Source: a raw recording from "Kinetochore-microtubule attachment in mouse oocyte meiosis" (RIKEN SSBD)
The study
The authors ask how the attachment of kinetochores to microtubules is regulated in space and time during meiosis I in mouse oocytes, including the parts played by Aurora B/C kinase and PP2A-B56 phosphatase.

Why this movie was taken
It is one of a set of live recordings of oocytes expressing mNeonGreen-Nsl1, PP2A-B56ε-mNeonGreen or PP2A-B56ε-mNeonGreen-Nsl1. Nsl1 is a kinetochore protein; joining B56ε to it was presumably meant to place the phosphatase subunit at kinetochores. Which fusion this oocyte had is not recorded; the file name lists only the two Nsl1 fusions. Left panel: confocal fluorescence, a maximum projection of 17 planes 1.5 µm apart; green is the fusion, magenta is H2B-mCherry (chromosomes). Right panel: transmitted light, middle plane only. Field 30 µm, 0.068 µm per pixel; 60 frames about 15.1 min apart, 0 to 891.3 min. The stage at the first frame is not recorded and no treatment time is given. Depth is lost in the projection, and fast events fall between frames. Whole-field jumps are probably microscope re-centring. Images are smoothed, with gamma 0.8 and one fixed contrast per channel, so a weak channel can show mostly background; bleaching is uncorrected.

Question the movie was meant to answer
In an oocyte expressing this fusion, where is the green signal relative to the chromosomes, and how do the chromosomes' arrangement and position change over time, if at all?

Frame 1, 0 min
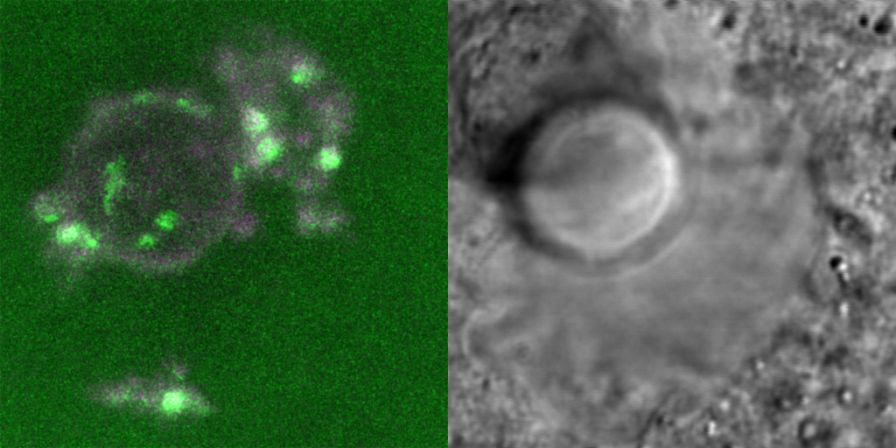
This is a fully grown mouse oocyte at the germinal-vesicle stage of prophase I. Its germinal vesicle is intact: transmitted light shows a smooth nucleoplasm, roughly 20 µm or more across, set in granular cytoplasm and holding one round nucleolus about 10 µm wide. H2B-mCherry shows uncondensed chromatin forming a rim around the nucleolus, with further masses beside it and one near the nuclear edge. The rim resembles the surrounded-nucleolus configuration, which in other work marks oocytes competent to resume meiosis; whether this oocyte is still held in arrest cannot be seen.

The Nsl1 fusion already concentrates in foci and patches on this chromatin and around the nucleolus. These are probably clustered centromeres, since mouse centromeres lie near chromosome ends and gather in chromocentres. Some patches that seem to lie inside the nucleolus are probably on its upper or lower surface, flattened by projection. A diffuse signal also fills the field. It is dimmer over the nucleoplasm than over the cytoplasm and faintest over the nucleolus, so part of it is probably unbound fusion kept out by the envelope, although background may contribute.

Normally, CDK1 activation breaks down the envelope, chromosomes condense into bivalents, and microtubules build a spindle and capture kinetochores. Aurora B/C destabilises those attachments, while PP2A-B56 opposes it. If this fusion carries B56ε, phosphatase placed at kinetochores could stabilise attachments early; if it is Nsl1 alone, the oocyte is a control. This frame cannot tell which.

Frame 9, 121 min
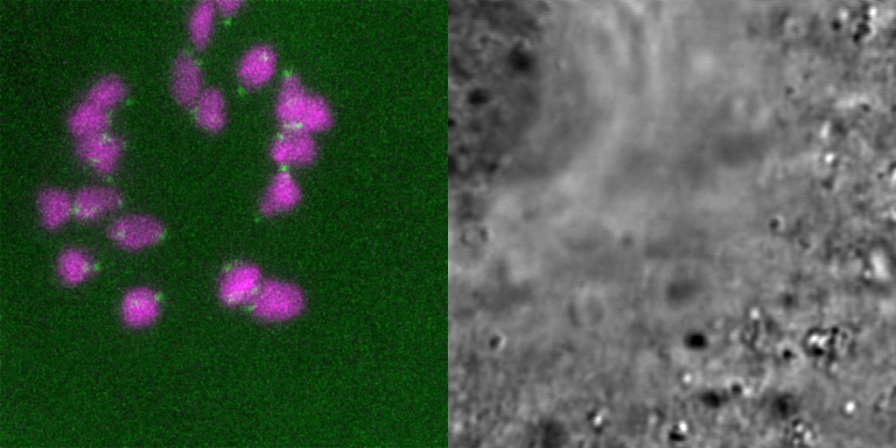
The oocyte has resumed meiosis and reached early prometaphase I. The diffuse fusion, dimmer over the germinal vesicle than over the cytoplasm at 15 min, fills the nuclear area by 30 min, so the envelope had probably become permeable by then. Its outline and the nucleolus remain visible at 30 min and are gone by 45 min. Breakdown therefore began between 15 and 30 min and finished by 45 min, presumably driven by CDK1. Chromatin that had coated the nucleolus first collapsed into tangled clumps, then resolved over about an hour into compact bodies roughly 3 µm across, probably bivalents. Condensation likely explains much of the brighter H2B-mCherry.

The Nsl1 fusion has gone from large centromeric patches to small dots at chromosome edges, some on opposite ends of one body, as expected when clustered centromeres separate and each kinetochore resolves. Dimmer dots may also reflect less fusion per site or bleaching.

The chromosomes now lie in an open ring, a little over 20 µm across, around a chromosome-free centre, with no compact plate. In mouse oocytes, chromosomes move along the surface of a spherical microtubule mass to form such a prometaphase belt [PMC12457643]; microtubules are unlabelled here, so that cause is a guess. The fusion's identity remains open.

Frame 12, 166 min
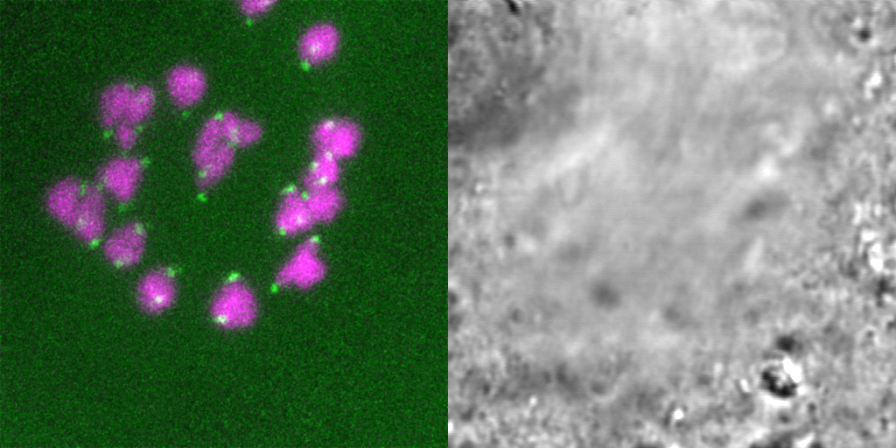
The oocyte is still in prometaphase I, roughly two to two and a half hours after envelope breakdown, and its kinetochores are becoming better defined while the bivalents remain unaligned. The Nsl1 fusion foci sharpen and brighten steadily through 151 min. The extra jump at 166 min is partly an imaging effect, because cytoplasm and transmitted light brighten with it. Bleaching would dim the foci, so more fusion is probably accumulating at each kinetochore, through continued synthesis or added Mis12-complex binding; tighter packing or a favourable depth could contribute. The surrounding diffuse signal drifts slightly down up to 151 min, so the foci are also gaining on the cytoplasm.

Several bivalents now carry foci at opposite ends, some just beyond the H2B-mCherry edge and one at the tip of a tapered body. That fits terminal mouse centromeres and could reflect early microtubule pulling, though neither attachment nor tension is measured.

The bivalents shift only a few micrometres and keep their ring, about 20 µm across, with no plate. A small group moves from its upper edge into the projected interior, so the "ring" may partly be a shell around a microtubule mass, with that group lying above or below it.

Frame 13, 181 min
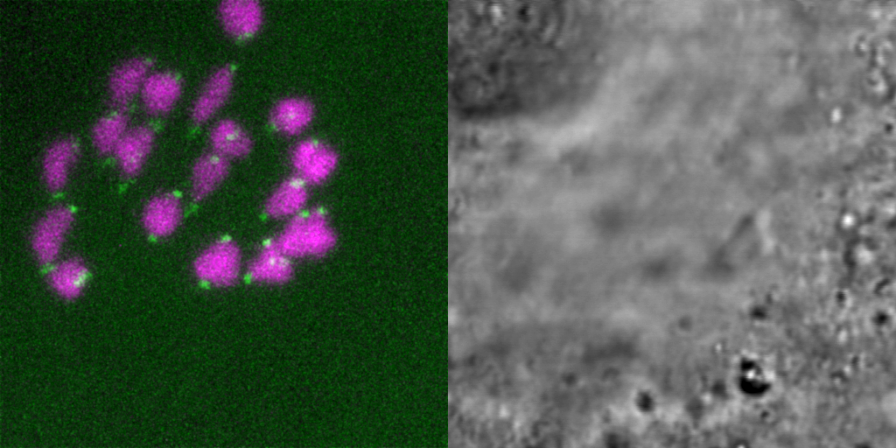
The bivalents are coming under a shared directional pull, suggesting that the microtubule mass is becoming bipolar about two and a quarter to two and a half hours after envelope breakdown. Several have changed from rounded to elongated bodies, with Nsl1-fusion foci at or just beyond opposite tips. The longest spans roughly 5 µm between foci, against about 3 µm in rounder bivalents at 166 min.

Many of these long axes now run nearly parallel. A few focus pairs were already tilted this way at 166 min, so the alignment is spreading rather than starting here. Homologous kinetochores pulled toward opposite poles while chiasmata hold the bivalent together would produce this shape. Rotation into the imaging plane could add apparent length, and neither tension nor attachment is measured.

The ring is breaking up as bivalents occupy its interior, yet they remain staggered along the common axis with no plate. Orientation therefore precedes congression here. Normal prometaphase could produce this timing, so it does not identify the fusion.

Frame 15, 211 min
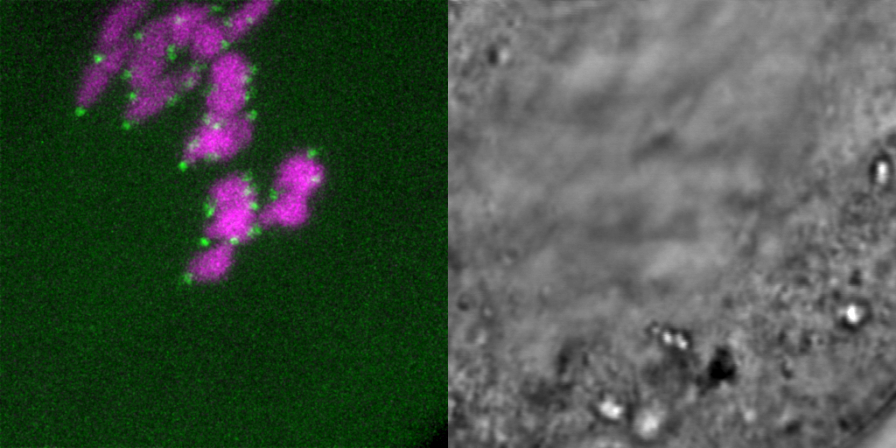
The bivalents are now beginning to congress, about two and three-quarters to three and a quarter hours after envelope breakdown. By 196 min the lower part of the ring had drawn together, and by 211 min the open centre is gone. Many bivalents have gathered into a loose, broken band, with a stretched, nearly parallel group beside its upper end.

The Nsl1-fusion foci are sorting with them: along parts of the band they line opposite flanks, and several sit at pointed chromatin tips. This strengthens the reading that homologous kinetochores are being pulled toward opposite poles, probably along an axis crossing the band. Neither the poles nor the attachments are visible, so correct biorientation remains a guess.

This is not yet metaphase, because gaps and staggered bivalents remain. Some chromosomes are also cut off by the field edge. The oocyte margin entering the field suggests re-centring or whole-oocyte movement, so the group's displacement cannot be read as spindle migration.

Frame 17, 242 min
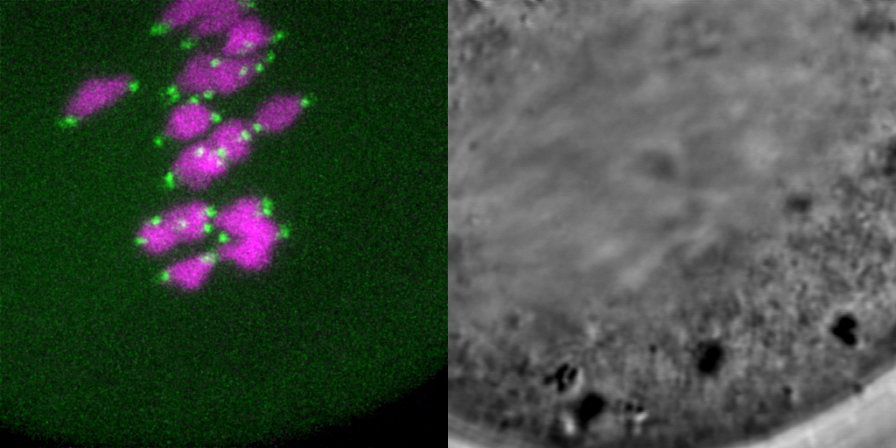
The bivalents are settling onto a common axis faster than they are forming a plate, so the oocyte remains in prometaphase I about three and a quarter to three and three-quarter hours after envelope breakdown. The stretched group beside the band has loosened, and by 242 min many bivalents form a broken column, most lying obliquely across it with Nsl1-fusion foci at opposite tips. This supports a bipolar pull on homologous kinetochores. Faint streaks in the granule-poor zone run roughly the same way and may be spindle fibres.

Congression is uneven. One bivalent lies several micrometres to one side, yet its foci span about 5 µm along nearly the shared axis, so it is probably stretched between both poles despite being off-centre. At the column's lower end, bivalents cluster into a lobed mass whose pairings cannot be resolved in projection. Closely paired foci there could be sister kinetochores or neighbouring bivalents. The fusion stays kinetochore-bound, but its identity remains open.

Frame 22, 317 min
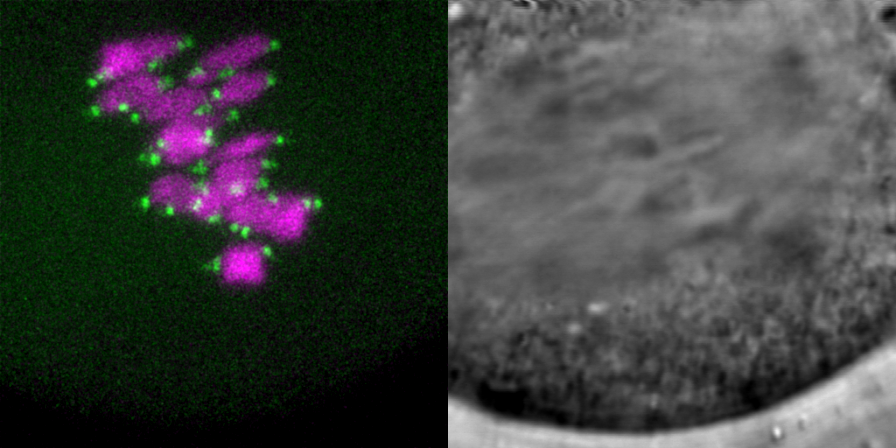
Congression is still advancing but has not produced a stable plate, so the oocyte remains in prometaphase I roughly four and a half to five hours after envelope breakdown. By 287 min the lower bivalents had packed together with Nsl1-fusion foci along both flanks, while others lay splayed to either side at the upper end. These outliers then drew inward, mainly between 287 and 317 min. The off-centre bivalent seen earlier first stayed out, apparently joined by a second (an 8 µm body with about four foci at 272 min is probably two overlapping bivalents).

Outliers kept foci at both tips, about 6 µm apart, as they returned, which fits opposed pulling that shifts in balance rather than one-sided attachment. By 317 min the bivalents form a staggered, oblique band with one rounder body just below. Streaks in the granule-poor zone run roughly along the bivalents, supporting a bipolar spindle. Slow or incomplete alignment could reflect weak error correction, but normal meiosis I also congresses slowly, so the fusion remains unidentified.

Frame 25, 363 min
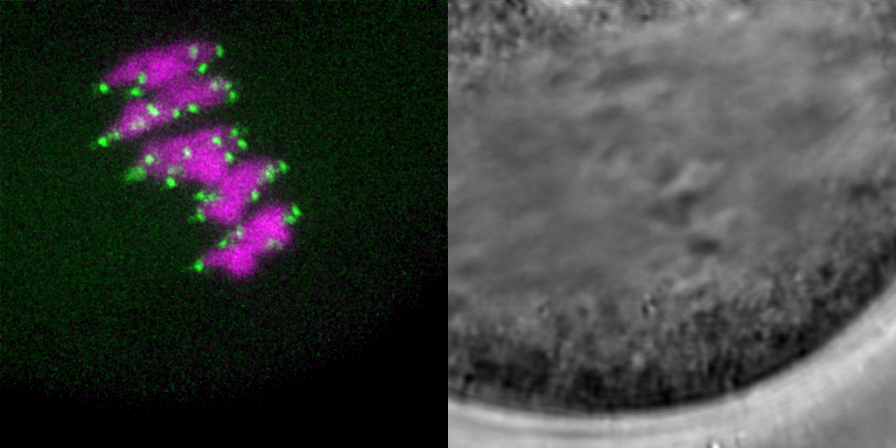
The oocyte is reaching a late-prometaphase, near-metaphase arrangement about five and a quarter to five and three-quarter hours after envelope breakdown, and it gets there through repeated excursions. At 332 min one stretched bivalent lies well to one side of the band, with Nsl1-fusion foci about 6 µm apart at its tips. At 347 min bodies project from both sides, and by 363 min no separate outlier remains. Bivalents cannot be tracked individually at this interval, but outliers on both sides suggest oscillating, roughly balanced pulling from two poles, or repeated attachment correction, rather than capture by one pole.

The bivalents now form a continuous but stepped column about 16 µm long, with most outer foci along its two flanks. The column runs more nearly across the bivalents' shared axis, as an assembling plate should. Foci inside the upper clumps probably mark overlapping, still staggered bivalents, so alignment is incomplete. Homologues show no sign of separating. This timing is compatible with normal meiosis I and does not identify the fusion.

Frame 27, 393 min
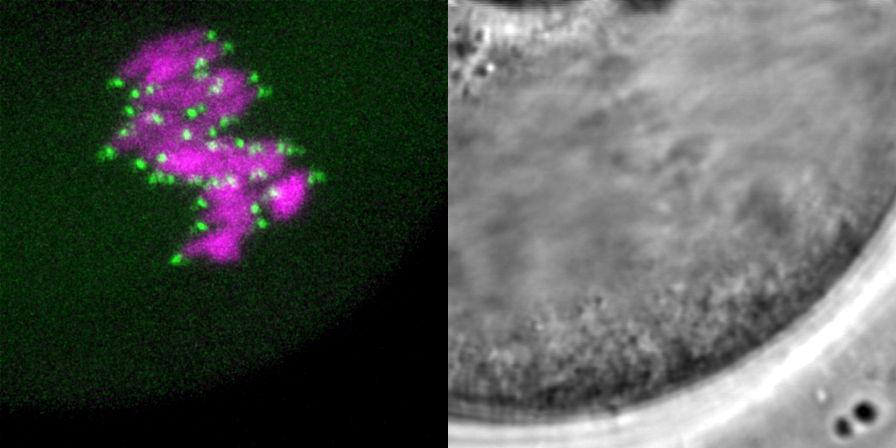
The oocyte has loosened its near-metaphase alignment without losing bipolar orientation, about five and three-quarters to six and a quarter hours after envelope breakdown. At 378 min the bivalents pack closer, but one lies below the column, with Nsl1-fusion foci about 5 µm apart at its tips, and H2B-rich chromatin bulges from the opposite flank. By 393 min the lower bivalent meets the group, while a compact body sits partly detached at that flank, leaving a broader, kinked band. The 363 min arrangement was therefore a transient approach to metaphase.

Many foci still lie at tips along the shared axis, with streaks in the granule-poor zone running similarly, so the spindle is probably still pulling from both poles. Foci inside the band suggest staggered or overlapping bivalents. Homologues have not separated. Continued repositioning argues against rigidly fixed attachments, but cannot identify the fusion.

The chromosomes continue a slow approach to the nearest visible oocyte margin. Their centre lies about 15 µm from it, against 16 µm at 363 min, 19 µm at 317 min and 20 µm at 272 min. Field jumps cannot produce this relative shift, so spindle migration is possible, but rotation or a focal shift could also contribute.

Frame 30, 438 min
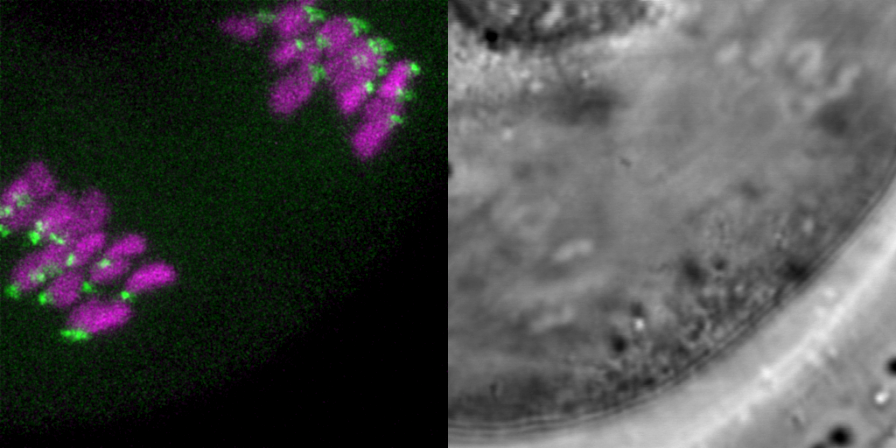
The oocyte has entered anaphase I and separated its homologues, roughly six and a quarter to seven hours after envelope breakdown. Until 423 min the bivalents remained in a stepped, increasingly compact band, with Nsl1-fusion foci gathering along opposite flanks. By 438 min two chromosome groups lie about 20 µm apart along that same axis, supporting the earlier guess that most homologues were bioriented. Perfect alignment was not needed first.

Spindle-checkpoint release, APC/C activation and separase cleavage of arm cohesin presumably dissolved the chiasmata, allowing the spindle to carry the homologues apart. In each group many foci lie on the poleward side with chromatin arms trailing inward, as expected when kinetochores lead. The visible gap holds no obvious lagging chromatin or bridge, but both groups reach the field edge, so accurate segregation cannot be confirmed.

The fusion remains at kinetochores; anaphase alone does not identify it. No polar body is visible yet.

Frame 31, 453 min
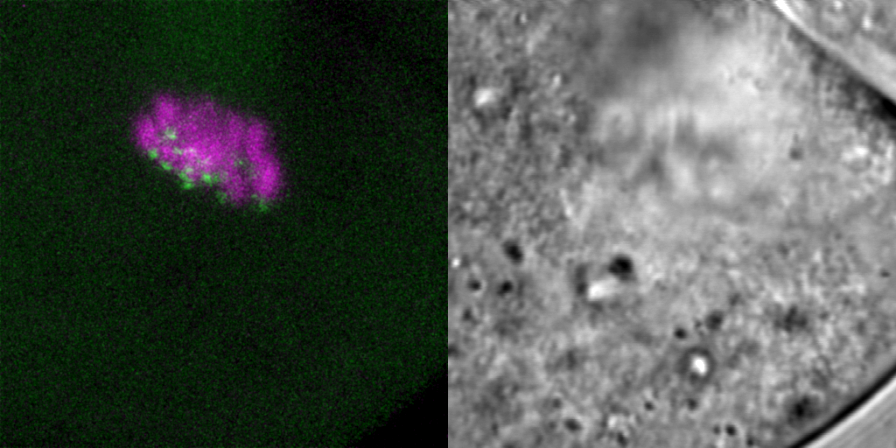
The segregated homologues in view have drawn together into one compact mass, which places the oocyte in late anaphase or telophase I. Chromosomes that were separate bodies with gaps at 438 min now form a block about 11 µm by 6 µm. In other oocytes, continued poleward transport and chromosome clustering produce this packing.

Many Nsl1-fusion foci still line one face, pointing the same way as in the lower group at 438 min, so this is probably that set with its kinetochores leading. The foci are smaller and dimmer. Kinetochore remodelling as CDK1 activity falls is possible, but so are depth, overlap and bleaching.

Cytokinesis is probably under way. The granule-poor zone extends from the opposite face, probably containing the spindle midzone, and diffuse fusion is brighter there in a column about 9 µm wide. To one side the diffuse signal drops into a dim cleft and partly returns beyond a new oblique boundary, as expected if a furrow is separating a second compartment on the trailing side of these chromosomes. Coarse granular cytoplasm surrounds the set elsewhere, so it probably lies on the oocyte side. The field has jumped and the sister group is out of view, so neither its fate nor spindle migration can be judged.

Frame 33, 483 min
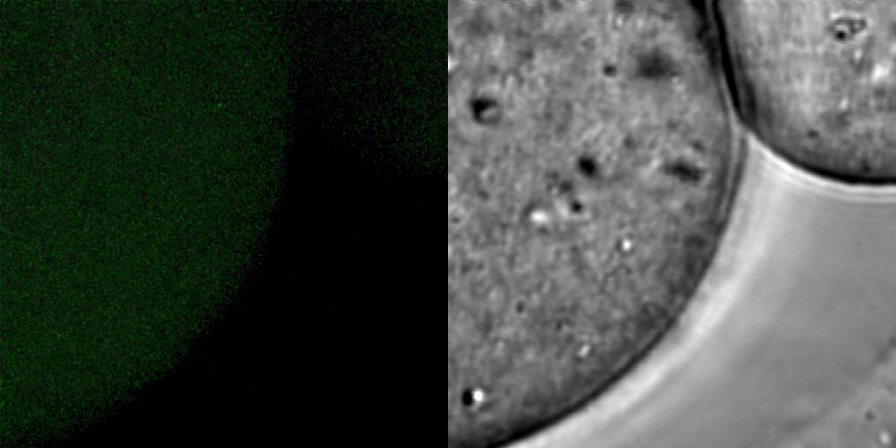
The oocyte has probably extruded, or is finishing extruding, its first polar body, roughly seven to seven and a half hours or slightly more after envelope breakdown. By 468 min a smaller, more strongly curved cell body presses against the oocyte. By 483 min a deep cleft and thin paired margins separate the two, with no thick zona pellucida between them, which argues against a neighbouring oocyte. The boundary seen at 453 min was therefore probably part of this division, in which an actomyosin ring normally pinches the cortex around the spindle midzone. The sharper margin could partly reflect a change in focus, and any remaining cytoplasmic bridge may lie out of view.

Both compartments carry a faint diffuse signal that falls off outside them, consistent with unbound fusion shared between them, though autofluorescence may contribute.

No chromosomes or kinetochore foci are visible. The field has shifted away from them, so this is neither decondensation nor loss of fusion, and meiosis II entry cannot be judged.

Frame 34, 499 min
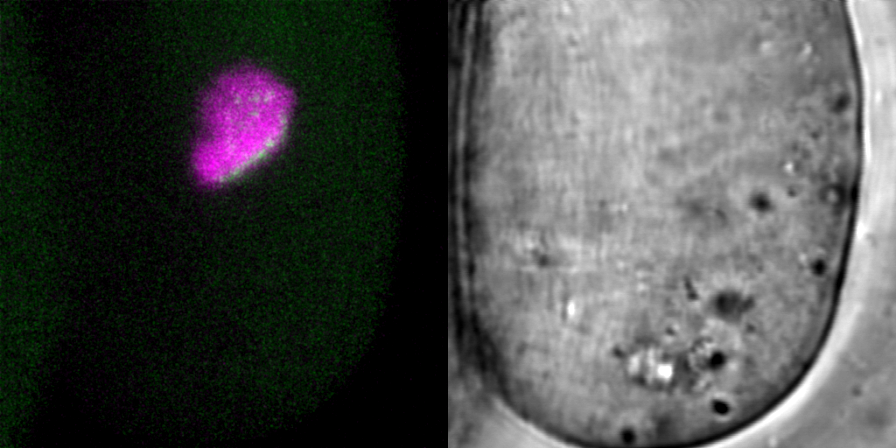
The first meiotic division has probably left the chromosome set now in view in the smaller compartment, roughly seven and a half to eight hours after envelope breakdown. The field has moved onto a chromatin mass lying inside the body separated at 483 min, so this set probably belongs to the first polar body. It is more likely the sister of the 453 min set than the same one, because that set lay in coarse granular cytoplasm with its kinetochores facing away from the forming boundary. Continuity cannot be traced across the gap.

The chromosomes remain condensed and packed into one mass, about 9–10 µm by 6 µm, with no visible nuclear envelope. Nsl1-fusion foci line the face away from the cleft, as expected if kinetochores led transport away from the division plane. Weaker foci over the chromatin may lie at other depths.

This compartment is about 26 µm wide and extends beyond the field, which is large for a first polar body. In other mouse oocytes, weak spindle movement after anaphase onset or a long anaphase spindle enlarges the polar body [PMC6168559]; either could apply here, but flattening could also contribute. The sister set, and thus meiosis II entry, remains out of view.

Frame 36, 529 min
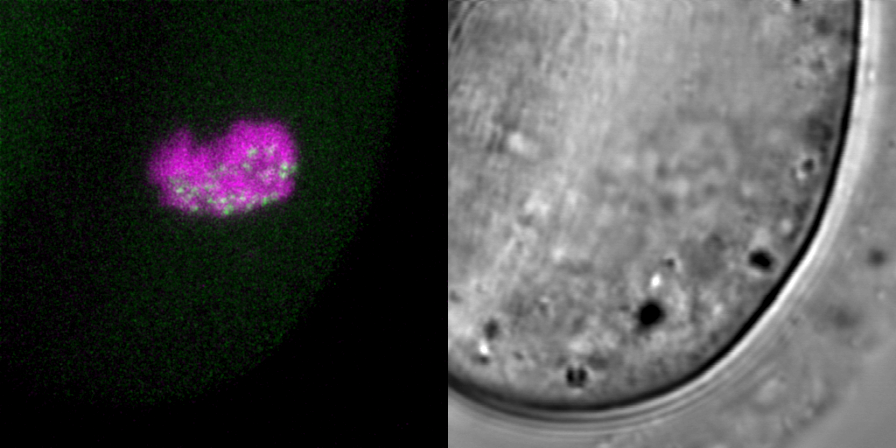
The chromosome set in view is probably loosening and turning after meiosis I, roughly seven and three-quarters to eight and a half hours after envelope breakdown. The smooth, wedge-shaped mass broadens by 514 min, then becomes a notched, two-lobed block about 10 µm by 6 µm. Its kinetochore-rich face turns away from the nearby lateral cell margin, and the chromatin loses some of its brightness. It stays condensed with no visible nuclear envelope, which fits the usual passage from meiosis I to II without an interphase nucleus.

Nsl1-fusion foci that mostly lined one edge now appear as many separate, sharper dots across the kinetochore-bearing half. The mass may have tilted to show that face, or chromosomes may be spreading as new microtubules engage them; brighter foci could also reflect added fusion. No plate has formed.

The cleft is harder to see in transmitted light, but the two cytoplasms remain distinct: diffuse fusion is about equally bright in this compartment and its neighbour, with a dim band between them at 514 and 529 min. The set therefore still lies in the compartment identified at 499 min, probably the first polar body.

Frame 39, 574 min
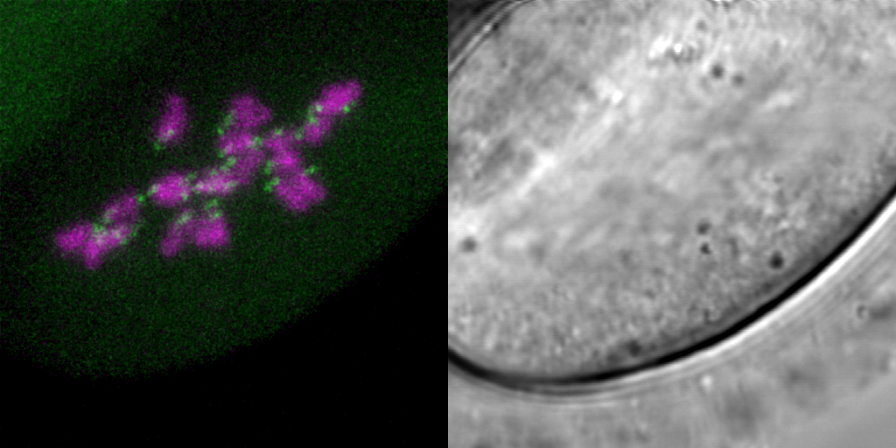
The chromosome set has entered a prometaphase II-like state roughly nine hours after envelope breakdown, opening without a visible nuclear envelope. The compact block loosens into distinguishable bodies by 544 min, lengthens by 559 min, and becomes a broken chain about 23 µm long by 574 min. Spreading probably accounts for much of the weaker H2B-mCherry.

Many bodies carry close-set Nsl1-fusion foci at one end, as expected of dyads whose sister kinetochores meet at a terminal centromere. Several peripheral dyads point these foci toward the chain and their arms away, probably because microtubules engage the kinetochores. The chain runs roughly along a granule-poor streak, so chromosomes may be strung along a forming spindle rather than aligned on a plate; streak and spindle cannot be equated with certainty.

The margin toward the neighbouring compartment is clear again, and the two cytoplasms are diverging. Diffuse fusion was similar in both at 529 min, but the neighbour brightens step by step to nearly twice this compartment by 574 min, while this one changes little. The neighbour is probably the oocyte, still making fusion, and this one the polar body, although it is over 20 µm wide.

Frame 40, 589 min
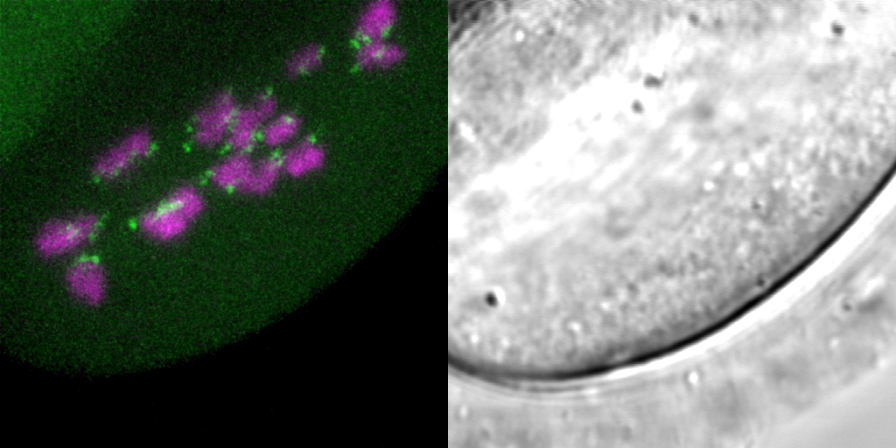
The chromosomes are dispersing further along a common axis instead of congressing, so this set remains in a prometaphase II-like state a little over nine hours after envelope breakdown. The chain seen at 574 min has broken into a loose central cluster with separate dyads toward both ends, spanning about 28 µm instead of 23. The outer cortex barely moves, so the chromosomes have shifted within the cell.

The outermost dyads at both ends point their Nsl1-fusion foci inward and trail their arms outward. Anaphase chromatids would lead with their kinetochores, so this argues against premature sister separation there. More likely these kinetochores face a long microtubule array, with their arms outside it. Roughly parallel streaks along the same axis support that, though microtubules are unlabelled.

Foci at both ends of one elongated body could mean sisters stretched apart or two overlapping dyads. No plate is visible, and weak spindle organisation or unfinished congression could explain this.

